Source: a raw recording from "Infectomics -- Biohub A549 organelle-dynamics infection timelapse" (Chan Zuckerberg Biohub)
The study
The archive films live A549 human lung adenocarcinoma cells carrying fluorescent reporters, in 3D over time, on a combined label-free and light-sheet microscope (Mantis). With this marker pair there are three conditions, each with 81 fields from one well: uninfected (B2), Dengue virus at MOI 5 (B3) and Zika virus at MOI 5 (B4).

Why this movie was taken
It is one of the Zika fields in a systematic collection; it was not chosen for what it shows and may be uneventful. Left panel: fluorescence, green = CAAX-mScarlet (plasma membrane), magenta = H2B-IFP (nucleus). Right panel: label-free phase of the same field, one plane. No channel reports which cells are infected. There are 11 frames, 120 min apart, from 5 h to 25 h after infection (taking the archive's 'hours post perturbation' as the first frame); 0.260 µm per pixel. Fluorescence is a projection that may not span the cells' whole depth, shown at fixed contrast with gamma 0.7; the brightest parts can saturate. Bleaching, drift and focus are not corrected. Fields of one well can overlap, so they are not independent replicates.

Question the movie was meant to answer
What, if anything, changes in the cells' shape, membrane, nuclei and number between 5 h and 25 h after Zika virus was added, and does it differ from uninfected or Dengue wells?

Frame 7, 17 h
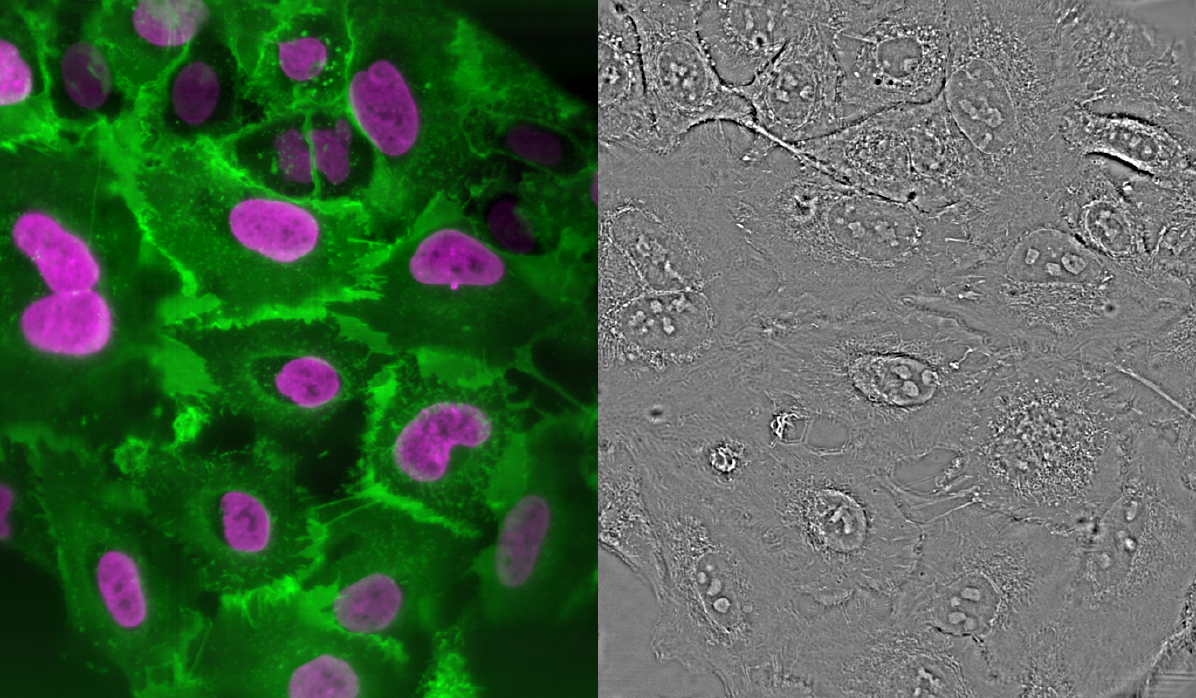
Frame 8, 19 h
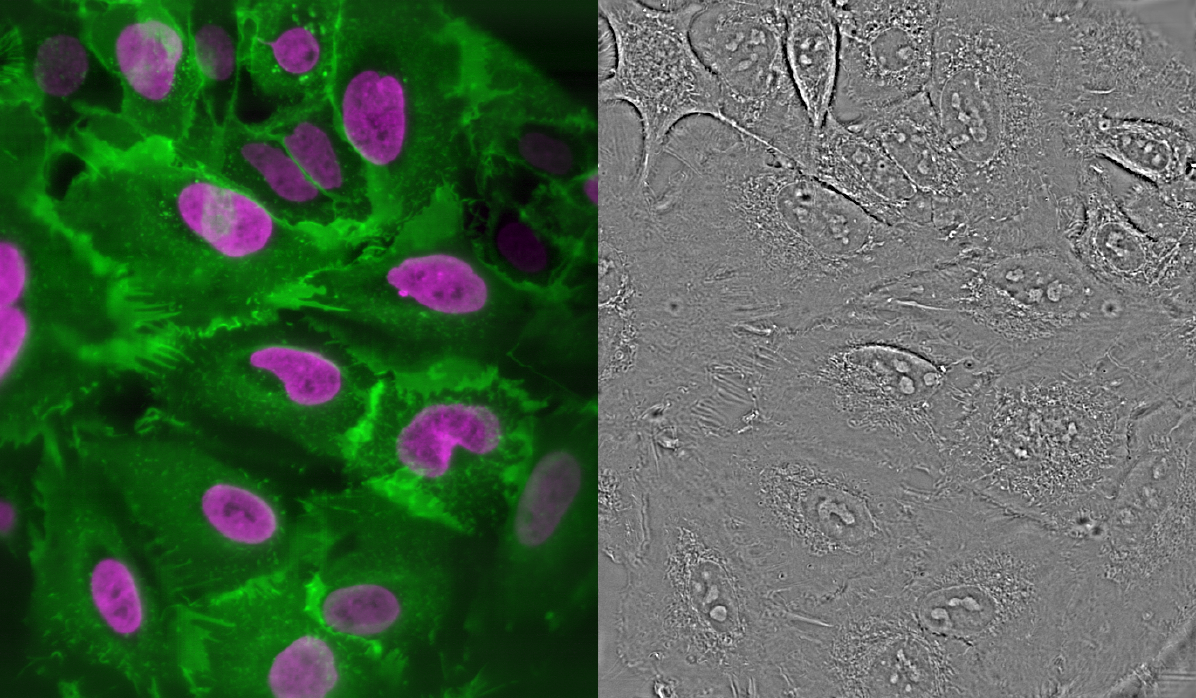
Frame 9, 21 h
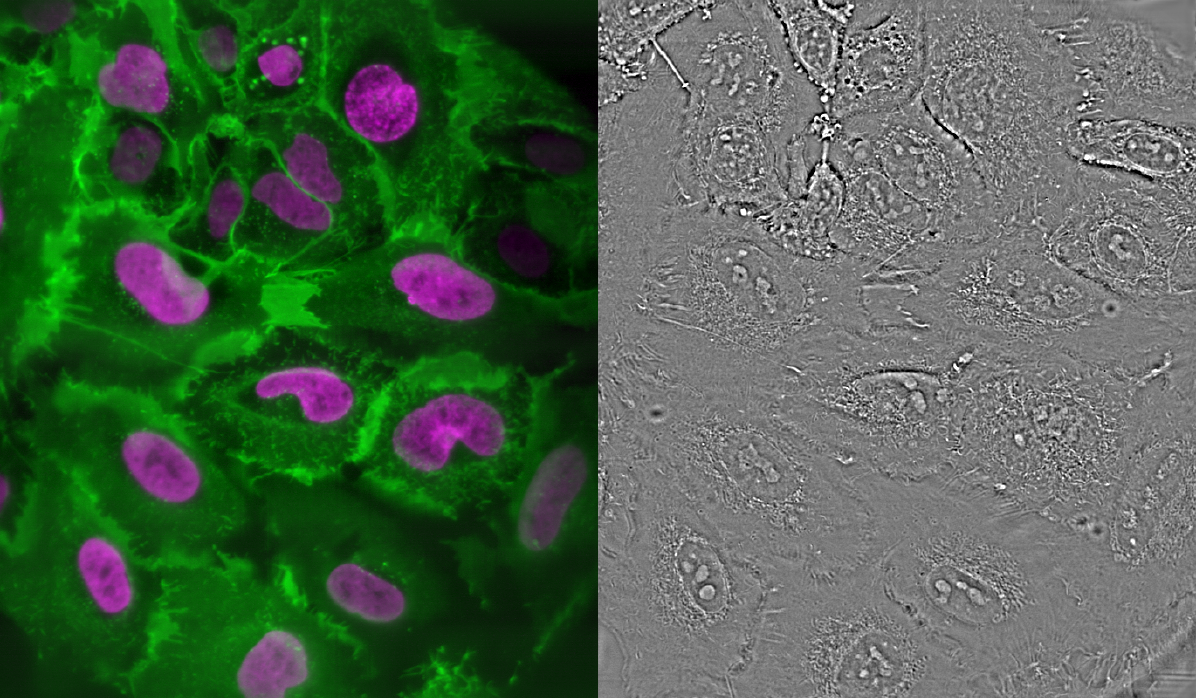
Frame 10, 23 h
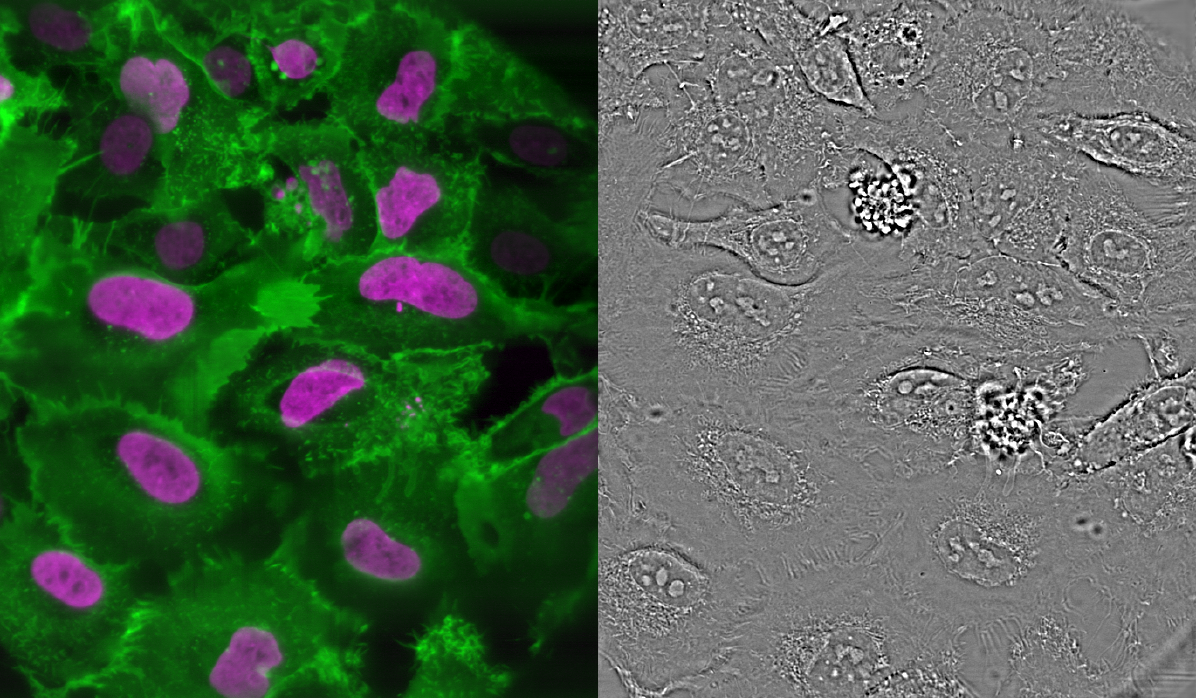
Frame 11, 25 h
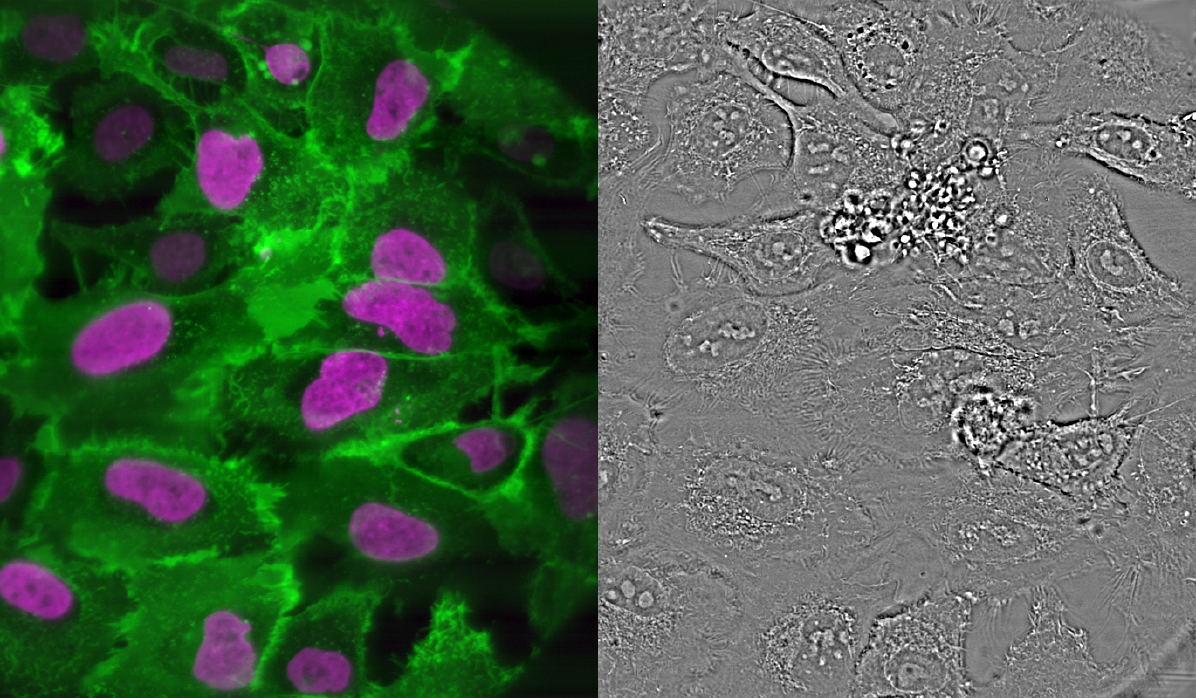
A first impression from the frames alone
Sisters that never separated are both lost within about eight hours of division. Seen: at 17 h two dim nuclei flank a straight new CAAX border. They smooth out by 19 h and stay side by side through 21 h, while the other probable sister pairs moved tens of micrometres apart. At 23 h one sister appears to be a blebbing cluster with H2B fragments, and the dim nucleus beside it is streaked and angular. By 25 h that nucleus is gone and the debris field is wider. Inference: linked loss of sisters could reflect a defect inherited through mitosis, such as DNA damage or missegregation, or infection of the mother before division. It could also be one sister dying and harming or displacing the other. Their failure to spread apart could be an early sign of poor fitness, though one pair cannot establish that.

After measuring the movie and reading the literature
Two newly divided sister cells lost together
In one Zika-treated field two daughter cells stayed side by side after dividing; one fell apart by 23 h and the other was gone, probably dead, by 25 h, but this is one pair with no proof of a common cause, and other side-by-side pairs in treated and untreated wells lived on.

What could not be tested comes first. Linked sister death needs many tracked divisions with matched neighbours; infection, DNA damage and caspase activity have no reporter; the z-stack is not available. The interpretation therefore stays open, and the claim covers one pair.

What is seen: a dim-nucleus cell divides between 15 and 17 h. A membrane border separates the daughters, but their nuclear centres stay 9.5-12 µm apart to 21 h. By 23 h the left daughter is a blebbing cluster with H2B fragments. A contracted third cell touching the pair at 21 h could have been the victim, but it is dimmer and is tracked alive to 25 h.

The second daughter is deformed at 23 h yet has normal brightness and nucleoli. At 25 h its nucleus is missing, nothing within reach matches it, and a second debris mass lies at its site. A test for overlap with the nearest bright nucleus was negative: variation 0.164, against 0.272 for a synthetic overlap. I infer death at about 0.8.

Could the processing have produced it? The projection may miss a nucleus lifted above its slab, and local dimming is real, since a neighbouring nucleus was partly darkened at 23 h. The fall to near background makes shadowing alone unlikely. No H2B fragments were caught there. Two-hour sampling hides mitosis and the second death itself. Display gamma was inverted for intensities; saturation does not affect these dim nuclei.

Against the interpretation: the pair's H2B total was unstable, so mass balance proves little. Three of 18 nuclei were lost between 21 and 25 h, one unrelated; chance would pair a dead sister with her partner about 12% of the time, before selection (my arithmetic). Staying together does not mark poor fitness: 3 of 3 other adjacent pairs survived, two uninfected and one in the Zika well, though their sisterhood is presumed. No second clear case appeared in five other movies, surveyed by eye. Debris is higher at 25 h in virus wells, but this is one well each and the Zika fields already started higher.

The nearest paper opened, PMC5180086, reports death of progeny after division in Zika-infected neural progenitors with an H2B reporter. Sister fate correlation is known in toxin-treated A549 cells (PMC6039982) and cisplatin-treated cells (PMC6299096). What remains new is only the setting, A549 at 15-25 h, in one pair whose infection status is unknown.

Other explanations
(1) Coincidence: about 50%. For: a third unrelated cell is lost in the same window; null 0.12 plus selection. Against: contact and timing.
(2) Inherited state (infection or damage in the mother): about 25%. For: sister fate correlation is established elsewhere. Against: no bridge, lagging chromatin or micronucleus visible at f7-f9, though mitosis itself was not sampled.
(3) Dying sister harms or displaces the other, or both meet the same local insult: about 25%. For: at f10 the second nucleus is intact but deformed beside the cluster. Against: the third dim cell, in contact at f9, survives.
(4) Second sister alive but hidden, shadowed or above the projected slab: about 20%, on a separate axis from 1-3. For: no H2B fragments at its site; a neighbour was partly dimmed at f10. Against: fall to near background, second debris mass, no match in the field, merge test negative.
(5) The third dim neighbour was the dead cell: rejected by tracking.
(6) Staying together is a sign of poor fitness: not supported, 3 of 3 comparison pairs survive.

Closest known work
Nearest: PMC5180086 (opened at passages). Zika-infected human neural progenitors with H2B-mCherry, 10 min imaging over 24-72 h, at least 500 mitoses per condition, with mock controls; reports death of progeny after division, complete loss of progeny, and a caption (bipolar division followed by death in interphase) that suggests a similar event. Left as new here: A549 cells and earlier times, in one uncontrolled pair with unknown infection status.
PMC6039982 (opened): A549 under yessotoxin; when both sisters die they tend to die the same way (Table 1). Differs: toxin, no virus.
PMC6299096 (opened at passages): sister times to death correlate at about 0.64 (93 pairs) under cisplatin; similarity not explained by proximity. Differs: colon cancer cells, drug.
PMC9431523 (opened at passages): Zika cytopathic effect in A549 by impedance, clearest about 3 days after infection; no lineages.
PMC7349056 (opened at passages): wild-type A549 showed little Zika death over 6 days at low dose; RIG-I knockouts died. Both caution against assuming viral killing at 21-25 h, though dose differs.

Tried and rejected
Third dim cell as victim: rejected. Lost sister merged into the bright nucleus: tested with a synthetic positive control, not supported. H2B mass balance as proof of one surviving sister at f10: dropped, because the pair's own total varied 659-1199. Bleaching or general focus loss: unlikely, other nuclei keep brightness, but local dimming does occur. Watershed did not split the touching sisters at f8-f9, so distances come from k-means. Debris measure (local phase SD): 25 h cover 7.28, 4.84, 5.93% (Zika), 11.77% (Dengue), 1.41, 2.39% (uninfected). Against reading this as virus killing: 5 h values are 3.15, 3.66, 2.54 (Zika), 1.32 (Dengue), 0.60, 1.76 (uninfected), one well each, and mitotic and retracted cells also score. My first report gave the uninfected pair spacing as 10-14 µm; the measured range is 10.8-15.2 µm.

